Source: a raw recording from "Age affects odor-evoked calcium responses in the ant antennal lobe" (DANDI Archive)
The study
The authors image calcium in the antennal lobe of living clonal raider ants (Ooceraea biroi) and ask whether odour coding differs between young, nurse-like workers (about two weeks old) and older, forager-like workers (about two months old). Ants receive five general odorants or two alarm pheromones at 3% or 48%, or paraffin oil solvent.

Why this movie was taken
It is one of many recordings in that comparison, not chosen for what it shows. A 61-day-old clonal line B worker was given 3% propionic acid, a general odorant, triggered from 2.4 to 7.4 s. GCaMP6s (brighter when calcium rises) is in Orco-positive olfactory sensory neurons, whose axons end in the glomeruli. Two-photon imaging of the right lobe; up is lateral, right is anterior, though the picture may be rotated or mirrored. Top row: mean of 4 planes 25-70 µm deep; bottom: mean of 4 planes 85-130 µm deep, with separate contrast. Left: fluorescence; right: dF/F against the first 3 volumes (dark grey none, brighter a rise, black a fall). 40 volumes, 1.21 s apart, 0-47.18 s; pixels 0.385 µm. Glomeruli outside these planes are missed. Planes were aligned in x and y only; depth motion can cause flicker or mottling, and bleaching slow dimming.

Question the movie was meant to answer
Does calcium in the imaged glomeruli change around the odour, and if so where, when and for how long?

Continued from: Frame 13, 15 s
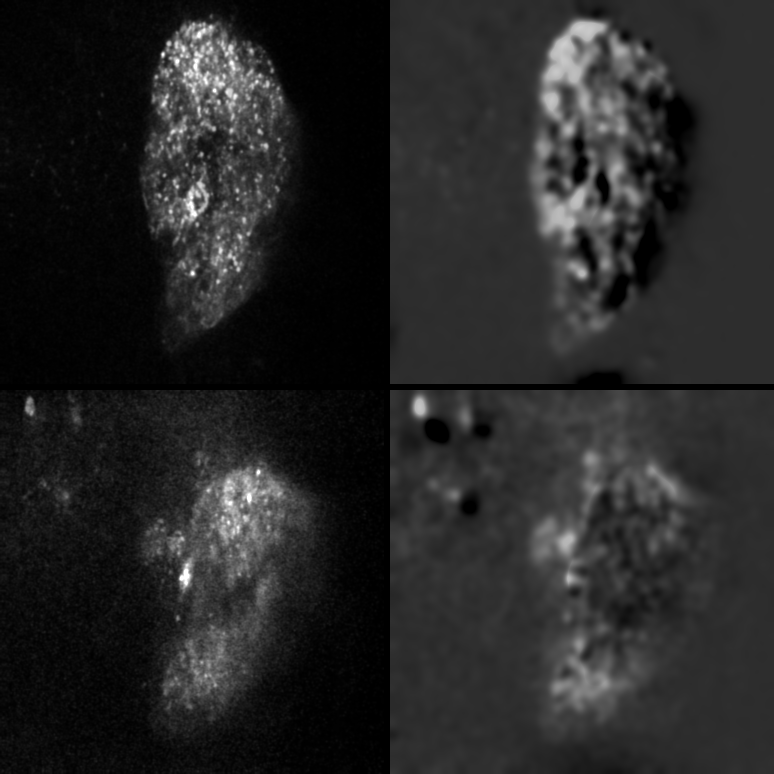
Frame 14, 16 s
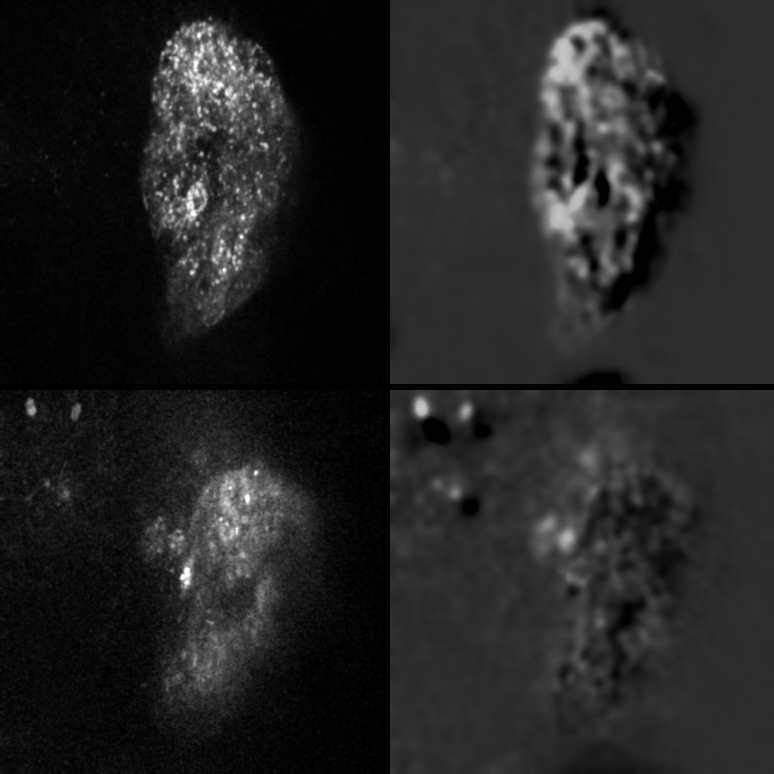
The deep neuropil has slipped back into sharper focus about 8.3 s after the valve closed, and the second territory's rebound has vanished within one volume. Its far end has gone from a broad rise to near baseline with dark pits, and the unlabelled gap is crisper and more negative. At the same moment, the smeared isolated spot has become compact again and the first territory's outer-rim rise has disappeared. GCaMP6s in sensory terminals usually decays over a second or more, so such a brief rebound, lost together with a distant rim, is best explained by movement. This weakens the delayed or spontaneous firing I left open at 15 s.

The small neighbouring cluster resolves into two compact raised spots as the tissue refocuses, so its terminals are probably in sharper focus rather than newly active. The superficial lateral rise persists but is pitted, with the opposite margin still strongly negative: the displaced baseline volumes still explain it better than a lingering propionic acid response.

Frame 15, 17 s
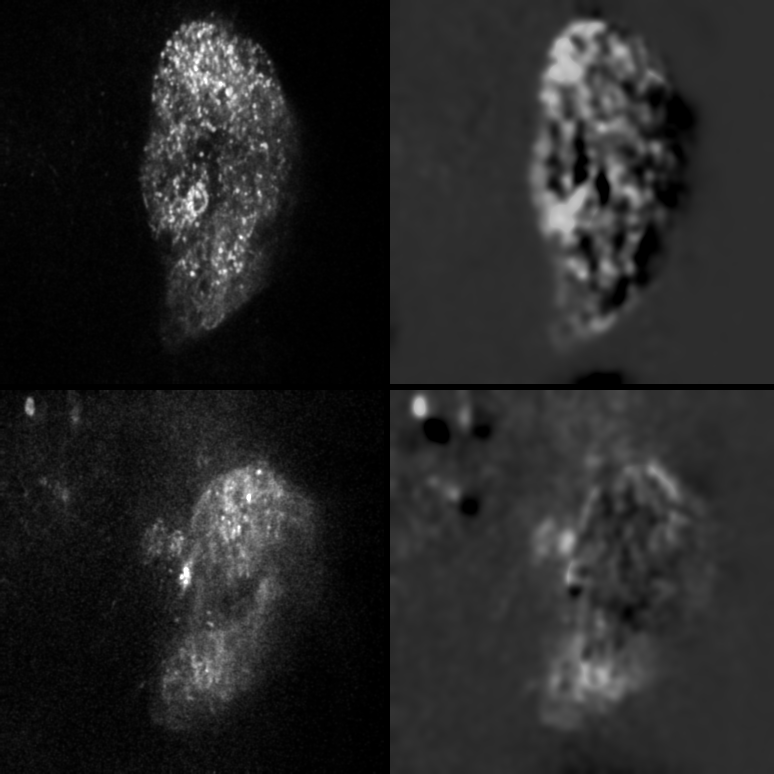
The deep lobe has swung back toward the position it held at 15 s, about 9.5 s after the valve closed, so this looks like a repeating movement of the brain or head rather than renewed propionic acid input. The second territory's far end brightens again in raw GCaMP6s and dF/F, the first territory's outer-rim rise returns, and one isolated spot smears while its neighbour stays compact. This same combination appeared at 15 s and vanished at 16 s. Gut or head muscles, or haemolymph pumping, could be rocking the tissue. Spontaneous bursts in these sensory axons could brighten the far end, but would not explain the spot.

The small neighbouring cluster loses its sharp pair of spots but does not dim overall, consistent with its terminals softening in focus rather than losing calcium. Superficially, faint neuropil refills part of the medial flank and a thin rise edges the medial tip, while the probably lateral rise is almost unchanged, still without an odour-like decay.

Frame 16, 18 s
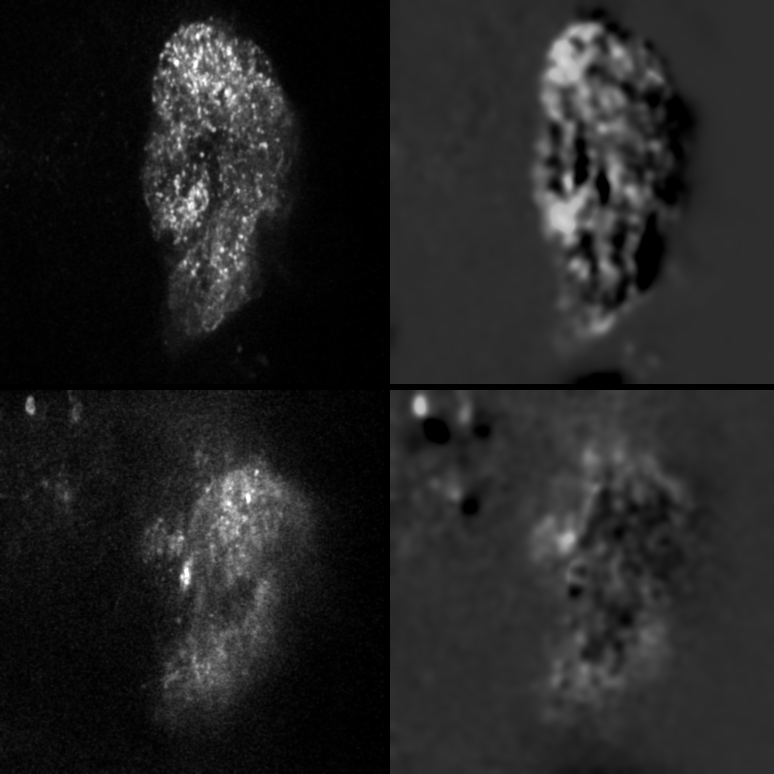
The medial end of the lobe is probably being displaced again, about 10.7 s after the valve closed, taking labelled terminals at both depths with it. The superficial neuropil's medial flank is notched once more, with resting GCaMP6s lost and a deep negative patch in dF/F. In the same volume, the second deep territory's far end loses most of its rise and its raw puncta blur. Calcium clearing from sensory terminals could not empty the superficial flank, so shared movement explains the pair better than a fading propionic acid response.

The first territory's outer-rim rise also fades, but the smeared isolated spot has not become compact. This corrects my 17 s reading that the spot, rim and far end swing together: the tissue deforms unevenly, so the spots are a poor guide to the lobe's position.

The ring-outlined superficial glomerulus has filled in, consistent with a depth change. The small deep cluster stays raised, and the superficial lateral rise is nearly unchanged.

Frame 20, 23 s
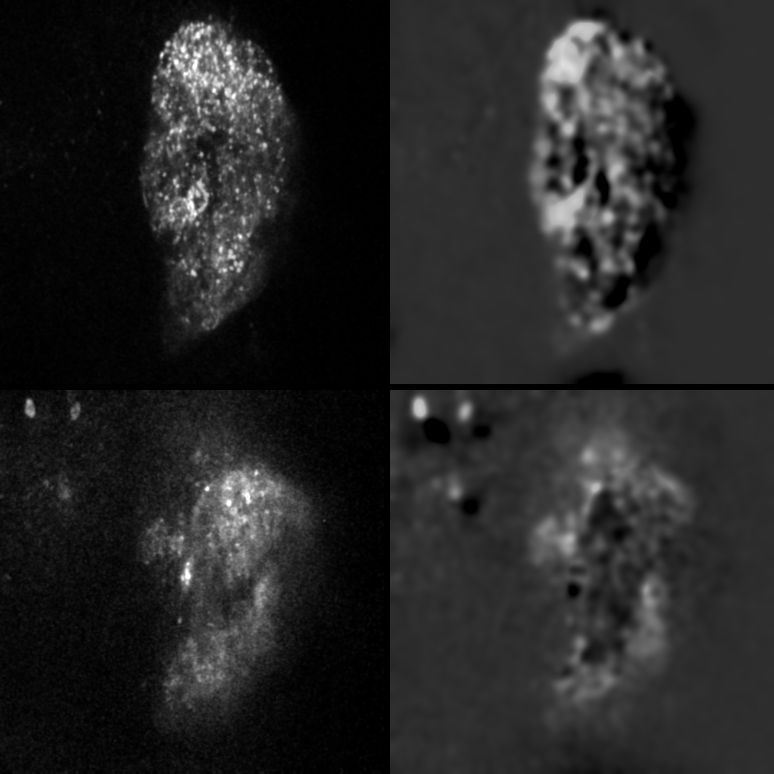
The lobe's medial end is still rocking, and between about 13 and 16 s after the valve closed it carries labelled terminals in and out of the imaged depths at both levels. At 19 s the superficial medial flank is still slightly notched, by about 2 µm, and the second deep territory is nearly flat. At 21 s the flank refills and the deep patch brightens, at 22 s both partly reverse, and by 23 s both return. This repeats the pairing seen at 17 and 18 s, so shared movement explains the deep rise better than renewed sensory firing.

Beside the unlabelled gap, a small ring with a darker centre appears at 21 s and persists to 23 s, probably terminals around a glomerulus coming into view. Local calcium entry remains possible, but it is too late to tie to propionic acid. The first territory's outer rim rises again while both isolated spots become compact, confirming that the spots track the lobe poorly.

A slower change joins the rocking. From 21 to 23 s the lateral end gains roughly 10% of resting GCaMP6s at both depths. A gain shared by superficial and deep terminals suggests slow drift in depth, and it is the opposite of a clearing odour response.

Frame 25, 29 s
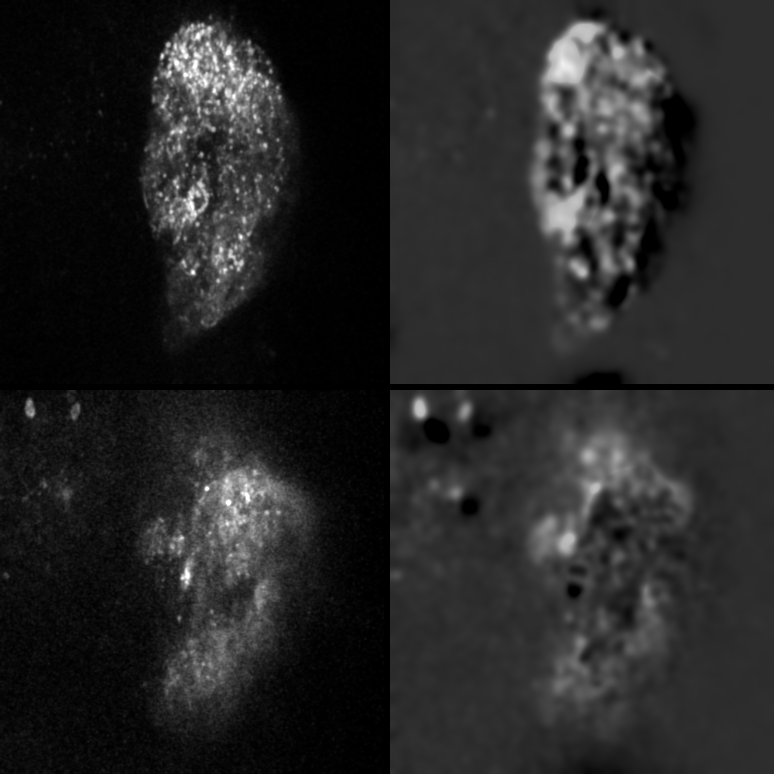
The second deep territory is probably tilting through the imaged depths between about 17 and 22 s after the valve closed, rather than receiving new sensory input. Its two parts trade brightness: the rise along the flank beside the unlabelled gap vanishes at 25 s while the far end brightens, peaking at 27 s. By 28 s the far end weakens and the flank returns, staying raised at 29 s. Separate axon populations firing in turn could look similar, but calcium should not clear from the flank within one volume, as GCaMP6s usually fades more slowly.

The small ring beside the gap weakens at 25 s and is visible again at 27 s, a volume before the flank, so my 23 s remark that it persists was premature; it is probably moving through focus. The neighbouring cluster's compact spot brightens gently over these volumes, either from the same tilt or from local spontaneous calcium. The superficial neuropil now hardly moves: its puncta match from volume to volume and its lateral rise is steady more than 20 s after propionic acid. A baseline taken while the lobe was displaced remains the best explanation for that rise.

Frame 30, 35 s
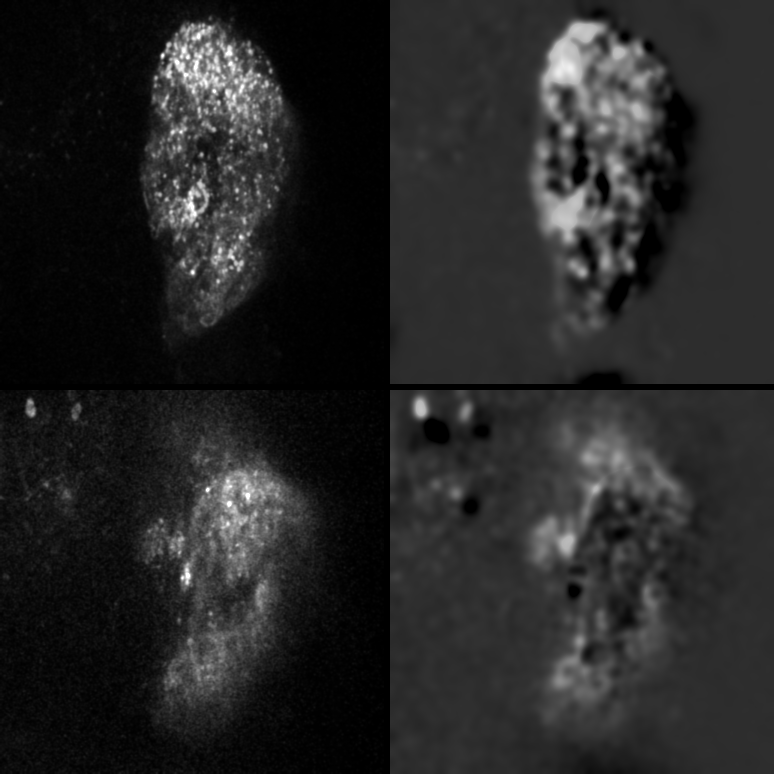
The second deep territory keeps moving through the imaged depths 22 to 28 s after the valve closed, with no sign of a delayed propionic acid response in its sensory terminals. The flank beside the unlabelled gap brightens at 30 s, is largely lost by 31 s, returns at 34 s and weakens again at 35 s. Repeated axon bursts could produce the rises, but GCaMP6s should not clear so fully within one volume, so rocking tissue remains likelier.

The far end is stronger when the flank is weak at 33 s, yet both are raised at 34 s. My simple tilt at 29 s is therefore incomplete; the territory probably also deforms or shifts in depth. The small ring outlasts most of the flank at 31 s, so it does not strictly move with it.

The neighbouring cluster's spot stays bright throughout, favouring lasting displacement over a brief calcium burst. The superficial lateral rise barely changes, again without odour-like decay.

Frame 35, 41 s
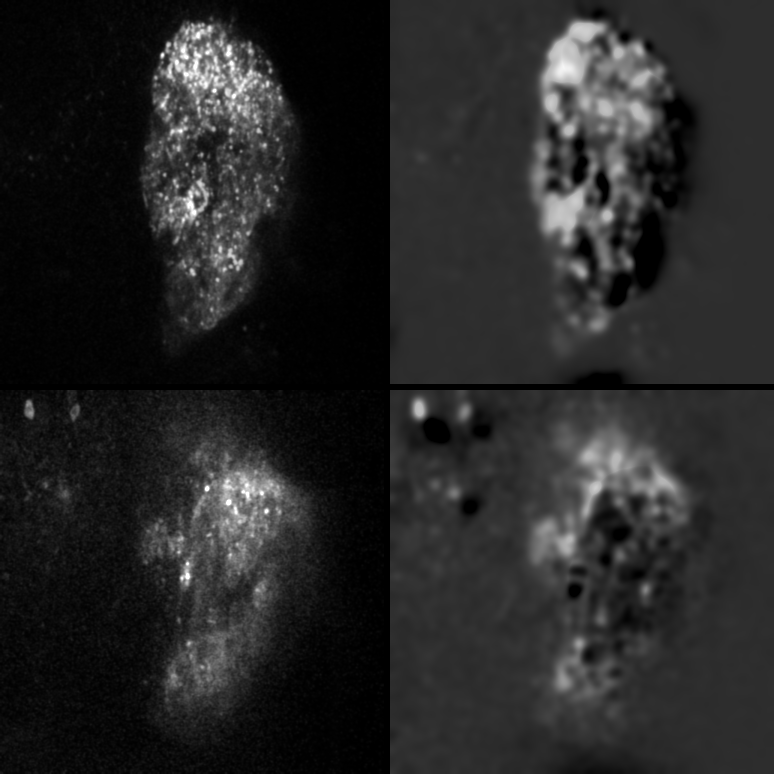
The lobe's medial flank is moving again, now almost 34 s after the valve closed, so odour is not needed to produce this motion. The superficial flank is notched most at 39 s, by about 3 µm, and by about half that at 41 s, a smaller version of the 5 µm notch seen during propionic acid at 6 s. The rest of the superficial neuropil stays almost still, so this is a local deformation and not the earlier posture of the whole lobe. By 41 s the first deep territory's outer rim brightens, its puncta sharpen and parts of its interior fall, a combination that also accompanied the 6 s notch and supports reading it as displacement.

The second deep territory's far end changes little. Its flank brightens briefly at 39 s, when the superficial notch is deepest, so the pairing I described at 18 to 23 s is not fixed; the two depths probably deform partly independently.

The neighbouring cluster's compact spot dims at 38 s and largely recovers by 41 s while the rest stays raised. A brief loss and return fits terminals slipping through focus better than steadily declining spontaneous calcium. The superficial lateral rise persists without odour-like decay.

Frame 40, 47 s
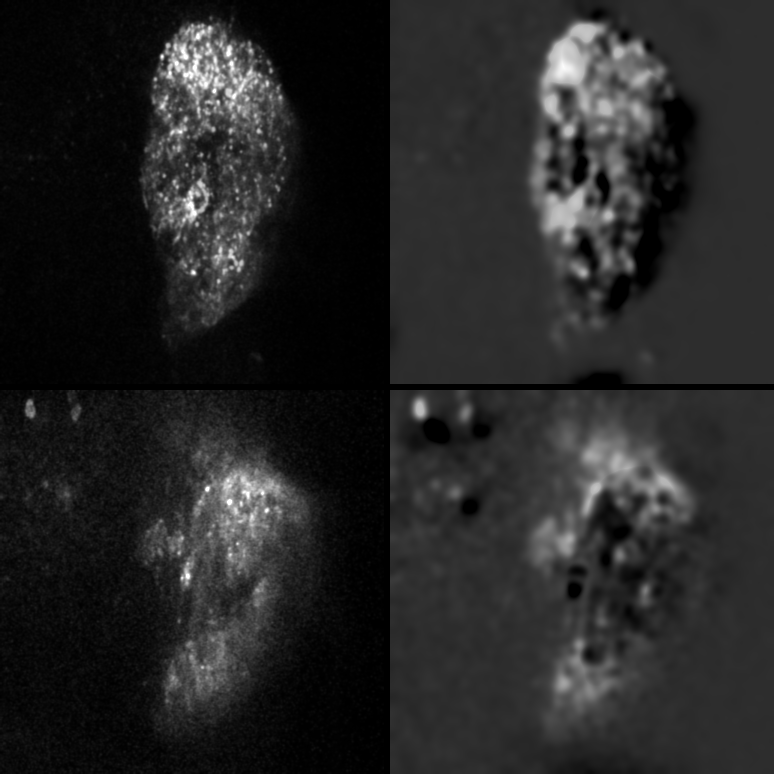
The lobe is nearly still to the end of the recording, almost 40 s after the valve closed, with only small local movements. The superficial medial flank is filled at 42 and 44 s, draws in by about 1 µm at 45 s and returns by 46 s. The second deep territory's far end is broadest at 44 s and shrinks slightly as the flank draws in, so moving terminals explain it better than late firing. The first territory's outer rim stays raised throughout, so my 41 s linking of rim and notch was too simple; the rim is probably a slower displacement.

The superficial neuropil's puncta still closely resemble their 0 s arrangement, so the strong lateral rise is largely set by the two displaced baseline volumes, with a slow drift added. That rise and the small cluster were present before odour and outlast it, so neither is a response. The focus on the deep far edge, bright from 6 to 11 s, is no longer raised. It is the only feature whose timing resembled input, but it varied with movement beside it. No imaged glomerulus shows a convincing calcium change timed to propionic acid. The sensory terminals may truly be silent, but movement could hide a weak response, and responsive glomeruli could lie outside these planes.

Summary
Odorants excite antennal sensory neurons, whose Orco-positive axons carry spikes into antennal lobe glomeruli. There, calcium entry brightens GCaMP6s, reporting the lobe's input. Propionic acid drives the ionotropic receptor IR75a in flies [PMC10313001]. In another ant, the acid co-receptor gene Ir8a is co-expressed with Orco in some olfactory neurons [PMC11160473], so a sparse response in labelled axons is plausible.

In this worker the living lobe mostly moved. At 1-2 s, before any useful odour exposure, it was displaced and lost about a quarter of its superficial signal, then returned toward its 0 s posture by 4-5 s. Those two volumes are most of the baseline, so the superficial lateral rise and the raised small cluster are built in. The superficial medial flank notched by about 5 µm at 6 s, refilled, and notched less at 12, 18 and 39 s. A glomerulus-sized focus on the deep far edge brightened at 6 s, peaked at 8 s and was gone by 12 s, beside the moving flank. The lateral end drifted slowly until about 25 s; from 23 s the lobe was nearly still.

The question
This movie answers only partly: it shows no convincing odour-timed calcium change, but cannot show that the terminals were silent. The lateral superficial rise and small cluster are raised at 0 s and 47 s, so they do not follow odour. The deep far-edge focus does fit the odour: about 30-40% up at 6 s, peaking about 1 s after the valve closed. However, it fell and rose again between 8 and 11 s, returned weakly at 15, 17 and 27 s, and did not show the same sustained rise in a second propionic acid recording from this ant. In another recording from the same ant, 3-hexanone raised two compact deep glomeruli by 5-6 s, steadily through similar jolts and beyond 15 s. Strong input is therefore detectable in this ant, and none like it appears here. A weak response could be hidden, and other glomeruli were not imaged.

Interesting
1. The medial flank is repeatedly displaced while much of the superficial neuropil keeps its outline. Muscle or haemolymph pumping may deform the lobe locally. I am fairly confident of the movement, not its cause. Faster volumes with a structural marker, plus video of the mouthparts and antennae, would test this.

2. One superficial glomerulus has a bright rim and dark centre at 0, 6, 13 and 47 s, but looks more filled at 11 and 18 s. Sensory terminals may form a shell around a core of other neurites, as in some other insects, with depth shifts cutting through the shell. Moderate confidence; high-resolution stacks with synaptic and projection-neuron labels would test it.

3. Compact ovals lie away from the deep lobe, and in later volumes a fine process runs near the dimmer one. They could be labelled cells, which would be unexpected because Orco sensory neuron bodies sit in the antenna, or autofluorescent tissue. Low confidence; GFP, Orco and nuclear staining, with unlabelled control ants, would distinguish these.

